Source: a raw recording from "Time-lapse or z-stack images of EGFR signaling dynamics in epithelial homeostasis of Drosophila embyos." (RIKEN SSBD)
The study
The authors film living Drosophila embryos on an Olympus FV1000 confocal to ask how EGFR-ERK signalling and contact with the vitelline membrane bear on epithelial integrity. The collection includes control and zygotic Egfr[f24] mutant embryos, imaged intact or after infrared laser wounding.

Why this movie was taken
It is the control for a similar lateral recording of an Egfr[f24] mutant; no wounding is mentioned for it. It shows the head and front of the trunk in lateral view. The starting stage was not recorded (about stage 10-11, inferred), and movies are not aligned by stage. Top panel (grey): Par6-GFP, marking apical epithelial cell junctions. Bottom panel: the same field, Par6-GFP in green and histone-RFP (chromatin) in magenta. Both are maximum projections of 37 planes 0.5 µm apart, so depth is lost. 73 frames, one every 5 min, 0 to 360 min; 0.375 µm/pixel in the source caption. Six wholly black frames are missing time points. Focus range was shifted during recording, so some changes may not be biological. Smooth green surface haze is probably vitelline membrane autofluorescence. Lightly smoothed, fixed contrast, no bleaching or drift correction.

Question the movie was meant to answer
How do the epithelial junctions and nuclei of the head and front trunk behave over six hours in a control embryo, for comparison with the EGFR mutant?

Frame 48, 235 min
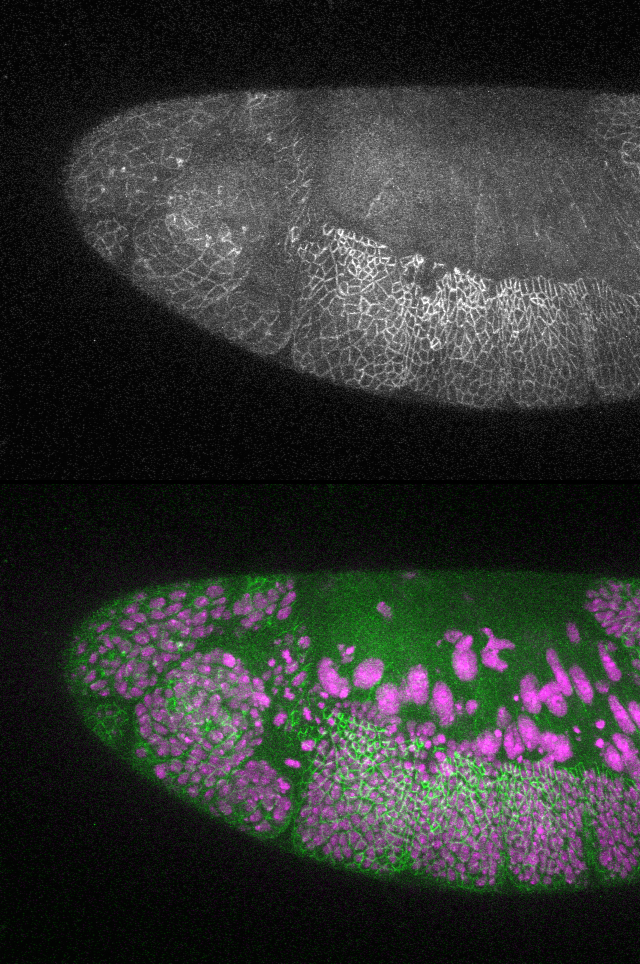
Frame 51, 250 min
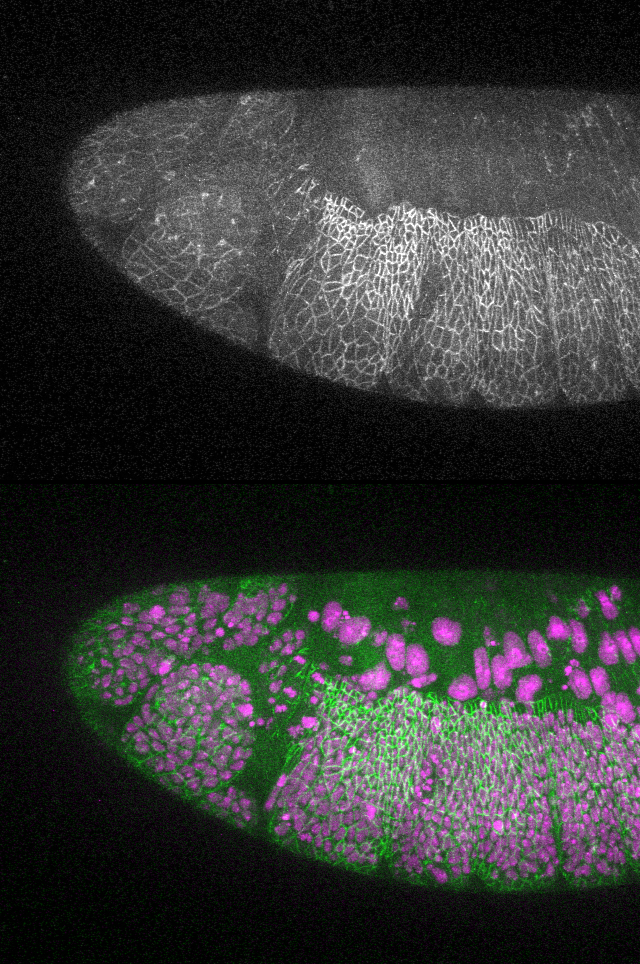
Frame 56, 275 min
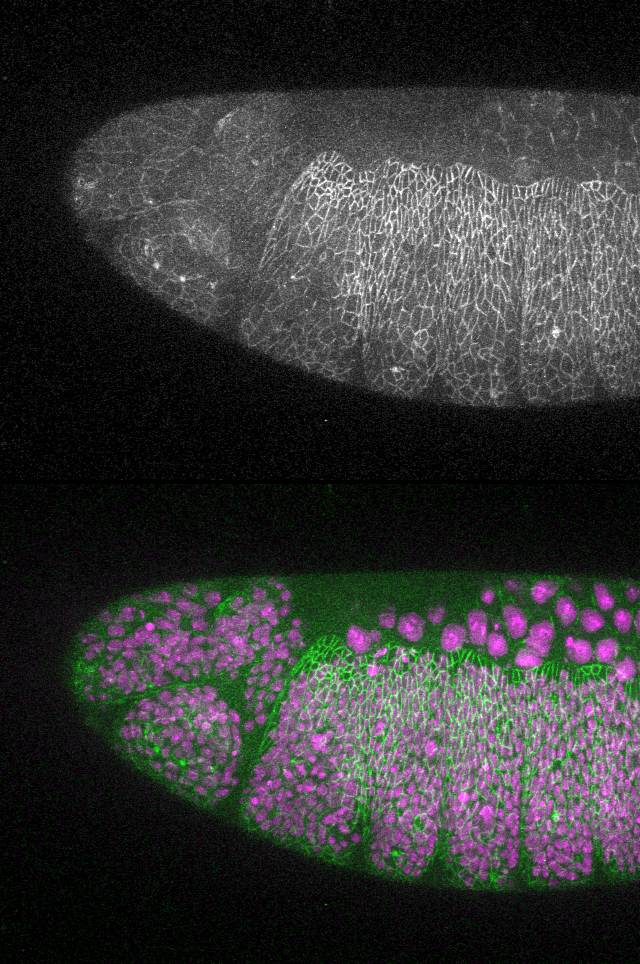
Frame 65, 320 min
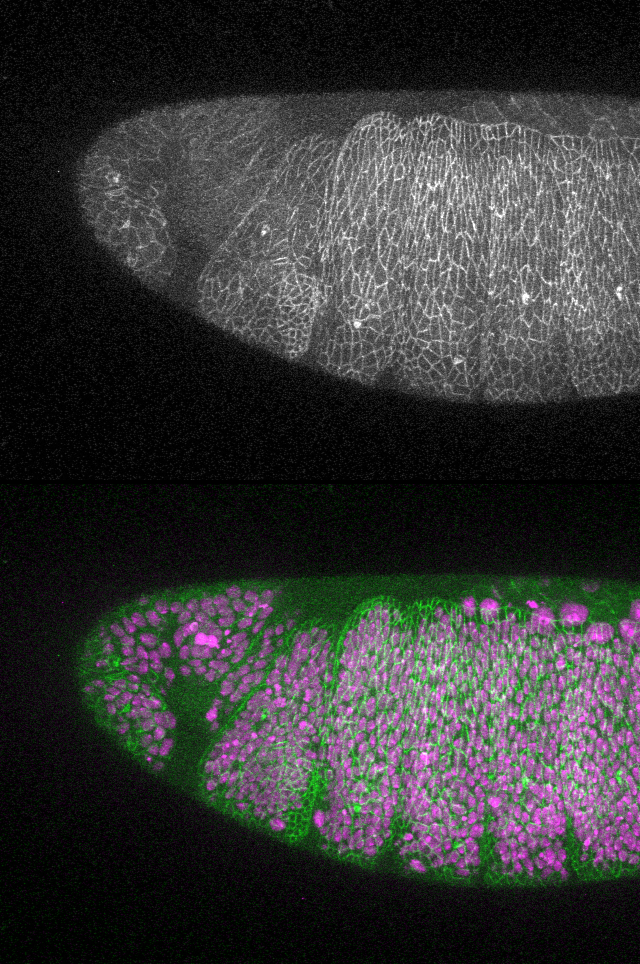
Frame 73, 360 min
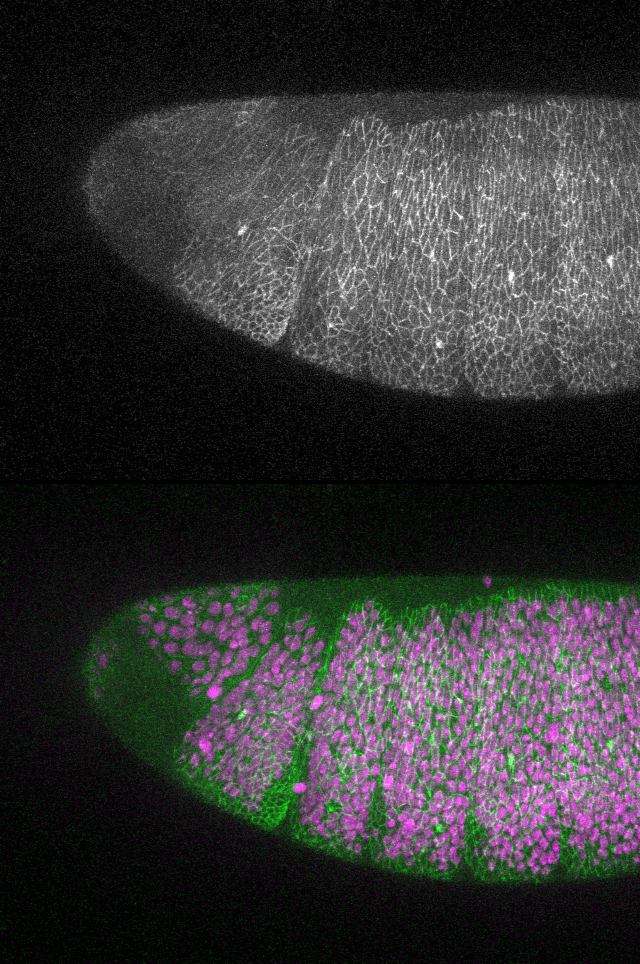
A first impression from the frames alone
Par6 foci fall at two heights: lower in the front blocks, higher in the rear blocks. Seen: single bright foci persist in successive trunk blocks and move with them to 360 min. In the last hour two forward foci lie nearer the ventral side and the next two farther back lie more laterally, so this is not one simple row. Inference: there may be two organ types with different segmental ranges, such as ventrolateral thoracic sensory or limb-primordium structures and lateral tracheal openings. One Par6-rich point per block also suggests selective apical constriction or clustered apices.

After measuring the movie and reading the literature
Segmental Par6 spots at two body heights
In the one normal fly embryo filmed, bright spots of a cell-polarity protein lie low on the flank in two neighbouring segments and higher in the three other segments in view, perhaps because different sense organs form in the thorax and abdomen, which was not tested.

What the foci are cannot be settled: the needed markers, optical planes and further embryos are absent, and the only other movie is a mutant without comparable epidermis. Everything below is 5 main foci on one side of one embryo.

Late in the movie, each of five consecutive trunk blocks carries a bright Par6 point. Three were above 5 robust SD in 14 of 14 usable frames from 60 to 73, and two in 12 of 12 from frame 62. Two heights are real: corrected for curvature, the two low foci lie 16-28 um from the visible ventral limb, the two behind them 42-56 um. They were separated by 15-28 um in 14 of 14 frames, and changing the assumed radius from 80 to 110 um does not merge them. Projection therefore does not create the difference in height, but it hides depth.

The first reader's simple front-to-rear statement holds for four blocks of five. The frontmost has a high focus, so the sequence is high, low, low, high, high. One-per-block is also too simple: B3 gains a weaker high spot, above 5 SD in 7 of 14 frames, and B2 has a weaker companion. The rear blocks have no low focus at that threshold (0 of 14 each), though the same test finds both low ones in 14 of 14.

Gnathal lobes ahead suggest that the blocks are T1, T2, T3, A1 and A2 (inferred). Known sense-organ maps differ between T1, T2-T3 and A1-A7, which makes sense-organ apices my preferred reading, at about 55%. The attractive pairing, Keilin's organ low and lch5 high, is only about 20%. Keilin's organs should also occur in T1, where a low focus appeared in 1 of 14 frames. And lch5 is expected to migrate ventrally, whereas the high abdominal foci simply rode with the surrounding epithelium, within 5 px. Migration may have ended earlier, so this is not decisive.

The tracheal reading of the high foci is less favoured (15%), because thoracic pits exist as well but B2 has no matching high focus. Dying cells are unlikely: histone is not raised. Saturated peaks prevent intensity comparison and may inflate the larger size of B4.

The text read in the source paper does not describe these foci. The nearest opened work is the larval sensillum map PMC12169854; what might be new is only that Par6-GFP shows such points live. This is most likely ordinary segment-specific anatomy, of modest interest.

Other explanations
1. First reader's pairing, low limb-primordium/sensory foci and high tracheal openings: about 15%. For: lateral, repeated, moving with the epithelium. Against: thoracic tracheal pits exist too (established knowledge), yet B2 has no high focus at 5 SD (0/14) and B3 only a weaker one (7/14); no lumen seen, though depth is projected.
2. Apical constriction or imaginal-type primordia without sense organs: about 15%. For: compact point among converging junctions. Against: nothing decisive.
3. Mixed unrelated structures that happen to look segmental, or variation of this embryo: about 10%. Only 5 foci on one side of one embryo.
4. Dying cells or debris: about 3%. Against: histone not raised, stable for an hour.
5. Projection artefact: about 2% for the in-plane heights, which survive R=80-110 um; depth and thus whether spots are in the surface epithelium remain open.

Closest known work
Nearest: PMC12169854 (opened, passages), larval external-sensillum map: Keilin's organ ventral in T1-T3; different patterns for T1, T2-T3 and A1-A7. Same: segment-group differences in position. Differs: larval ultrastructure, no Par6, no live embryo.
PMC6813078 (opened, passages): lch5 in seven abdominal segments, dorsal at stage 12, lateral by stage 15; thoracic chordotonal organs do not migrate. Differs: neuron/glia markers, and no ventral migration relative to epithelium was seen here.
PMC6162442 (opened, passages): Keilin's organ from centre of ventral leg primordium. Differs: review of genetics.
PMC552318 (opened, passages): abdominal sense-organ names.
PMC10108703 (opened, passages; source).
Left as new, if the reading holds: only that Par6-GFP shows these points live.

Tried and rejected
First detection script gave no output; rerun. Single curvature-distorted row rejected: separation 15-28 um in 14/14 frames. Exactly one focus per block rejected: weaker extra spots in B2 and B3. Simple front-low, rear-high rejected for all 5 blocks. My earlier 35% for Keilin's organ plus lch5 was reduced to 20% after the T1 census and the tissue-motion test. Tissue motion used cross-correlation with foci masked; it was not validated on an independently moving object, so slips of several px (B2 9 px, B3 7 px, B1 5 px) are not interpreted. Panel offset 484 px checked, r=1.0.

